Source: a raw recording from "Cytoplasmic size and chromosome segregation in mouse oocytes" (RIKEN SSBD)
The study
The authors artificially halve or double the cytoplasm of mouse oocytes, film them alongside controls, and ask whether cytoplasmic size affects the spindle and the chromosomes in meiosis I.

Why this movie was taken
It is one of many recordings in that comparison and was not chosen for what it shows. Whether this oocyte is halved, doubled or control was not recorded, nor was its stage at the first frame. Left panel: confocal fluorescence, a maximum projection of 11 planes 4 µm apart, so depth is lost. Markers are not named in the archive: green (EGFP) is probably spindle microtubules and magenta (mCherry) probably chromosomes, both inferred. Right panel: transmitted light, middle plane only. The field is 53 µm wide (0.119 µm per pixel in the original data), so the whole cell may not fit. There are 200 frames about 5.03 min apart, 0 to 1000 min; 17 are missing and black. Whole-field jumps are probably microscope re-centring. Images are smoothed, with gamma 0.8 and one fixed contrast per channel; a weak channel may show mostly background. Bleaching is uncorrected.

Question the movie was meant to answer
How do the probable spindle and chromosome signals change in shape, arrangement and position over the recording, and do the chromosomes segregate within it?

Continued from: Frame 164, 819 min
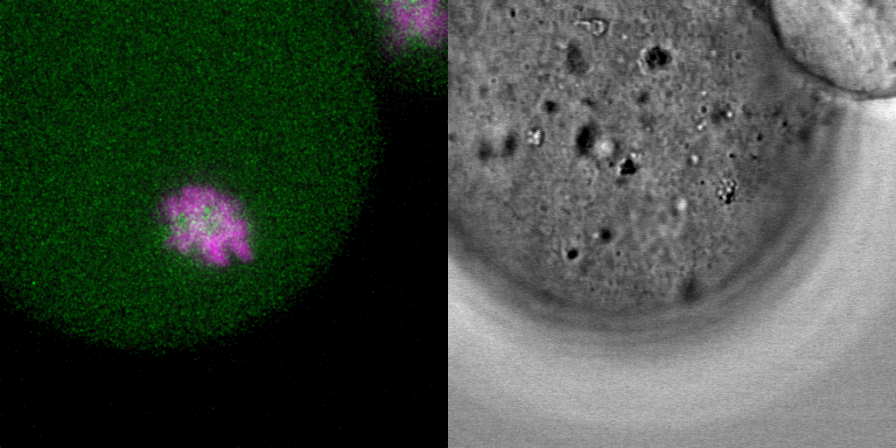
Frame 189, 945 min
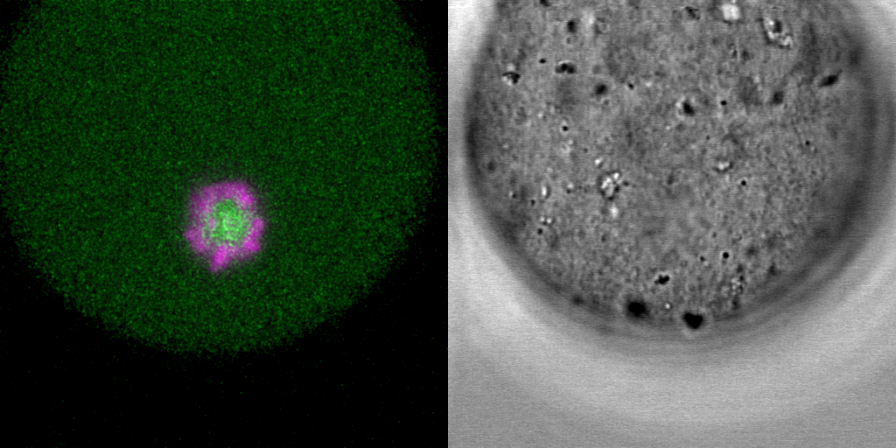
The larger half of the divided oocyte has cleared most chromosomes from the middle of its meiosis II spindle and now holds them in a ring around a dense microtubule core. At 819–839 min its clumps still overlap the interior. The rim becomes the richer part by about 844 min, a beaded ring about 10 µm across is clear by 854–864 min, and it persists to 945 min. Microtubule growth and chromokinesins probably push the chromosomes outward, as I inferred for meiosis I. This could be a prometaphase belt or a metaphase II plate seen end-on, but poles cannot be seen. One clump protrudes at 945 min, so alignment may be incomplete.

No chromosome groups separate. In other mouse oocytes, Emi2 holds metaphase II until fertilization, though arrest is not yet shown here.

The spindle centre moves from about 12 µm to about 18 µm from the nearest visible cortex by 879 min, then back to about 15 µm by 945 min, so there is no sustained migration. This half stays about 51 µm wide. The smaller half's chromosomes are out of view, so their progress is unknown.

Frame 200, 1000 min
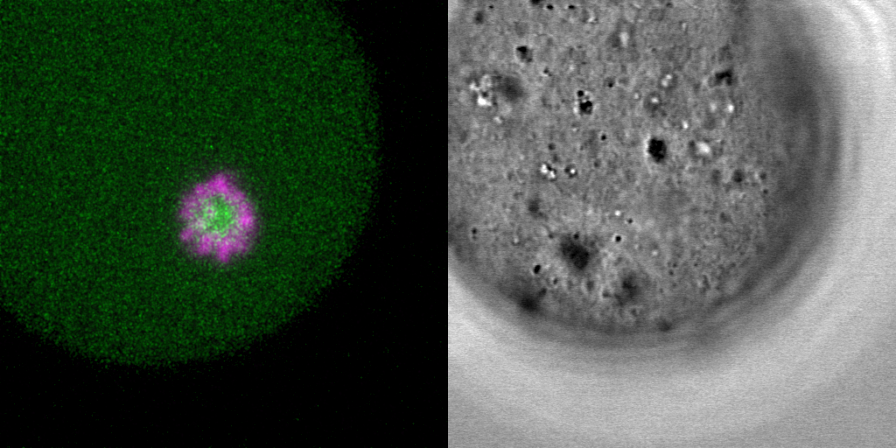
The larger half of the divided oocyte is holding its meiosis II spindle without separating chromatids. The probable chromosomes remain a beaded ring about 10 µm across around a microtubule core. A clump juts from one side at 945 min and from other sides at 965 and 975 min, and the ring is more even by 1000 min. Chromosomes are probably oscillating on the spindle, or the ring is turning.

The ring's persistence fits a metaphase II plate seen end-on, with Emi2 probably restraining the anaphase-promoting complex, although a prometaphase belt remains possible. The wait, now about 5 h after anaphase I began, is consistent with arrest but does not prove it. The spindle stays roughly 15 µm from the nearest visible cortex, so no migration is evident, while cytoplasmic granules rearrange, probably by stirring or rotation.

Over the recording, then, chromosomes segregate at meiosis I without a prior plate and into clearly unequal halves, but no meiosis II segregation is seen. The smaller half's fate and the accuracy of segregation remain unknown.

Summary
A mouse oocyte leaves prophase arrest by dissolving its nucleus, then builds a spindle without centrosomes, mainly from microtubules promoted by chromatin and organizing centres. Here the nucleus and nucleolus vanish between 20 and 25 min, and probable microtubules gather around the chromosomes from 45–50 min. By 126 min the bivalents begin to line a microtubule mass near the cell centre, and this arrangement persists, shifting slightly, until about 598 min. Between about 603 and 628 min the spindle comes to appear elongated, from about 14 to 25 µm, through reshaping or a changed view, with bivalents scattered along it. Anaphase I starts at about 688–698 min, about 11 h after nuclear breakdown, without a clear preceding plate. A large, irregular cleavage then puts one chromosome group in each of two bodies, about 50 and 30 µm across and so roughly 5:1 in volume, instead of extruding a small polar body. No nuclei re-form. By 799–804 min microtubules mingle with both groups, indicating entry into meiosis II. In the larger half, chromosomes form a ring around microtubules by about 854–864 min and hold it to 1000 min without separating.

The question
Partly answered. The probable chromosomes do segregate at meiosis I: two groups first stand apart at 698 min, separate further at 704 min, and occupy different halves by 724–729 min. The spindle goes from a roughly central round mass (126–598 min) to an elongated body (613–693 min), then a midzone and shrinking bridge (714–764 min). It approaches the cortex to about 20 µm near 513 min and 19 µm near 643 min but returns toward the centre each time, so no sustained migration is evident. Meiosis II spindle assembly follows, but no second segregation is seen in the larger half, and the smaller half is lost from view. The projection hides poles and depth, chromosome counts are unreadable, and one oocyte of unrecorded size class cannot show an effect of cytoplasmic volume. Its diameter of 54–58 µm, against 70–80 µm for a usual mouse oocyte (PMC4728387), suggests a halved one.

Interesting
1. Anaphase begins although clumps lie along the whole spindle and at its ends at 693 min. In two other recordings of this set the chromosomes gather into a band across the spindle, so the failure is not general. The checkpoint may tolerate misalignment. Moderately sure, since projection could mislead. Test with three-dimensional kinetochore tracking, Mad2 and securin reporters, and Mps1 inhibition.

2. The oocyte cleaves through a large part of its cytoplasm, with blebs and extra lobes. An undisplaced spindle may have placed the furrow deep in the cell, as happens when anaphase spindles move too slowly in other mouse oocytes (PMC7341875), or manipulation may have disturbed the cortex. Sure of the large cleavage, unsure of its cause. Test by imaging actin and myosin in halved, doubled and control oocytes, and by blocking migration through formin-2 loss.

3. A small chromosome body trails in the midzone at 714 min; one beside the larger half's group at 759 min later merges with it. It may be a laggard drawn back in, possibly into the wrong half. Fairly sure of lagging, unsure that it is the same body or missegregated. Test with kinetochore-labelled tracking and chromosome counts or single-cell sequencing of both halves.

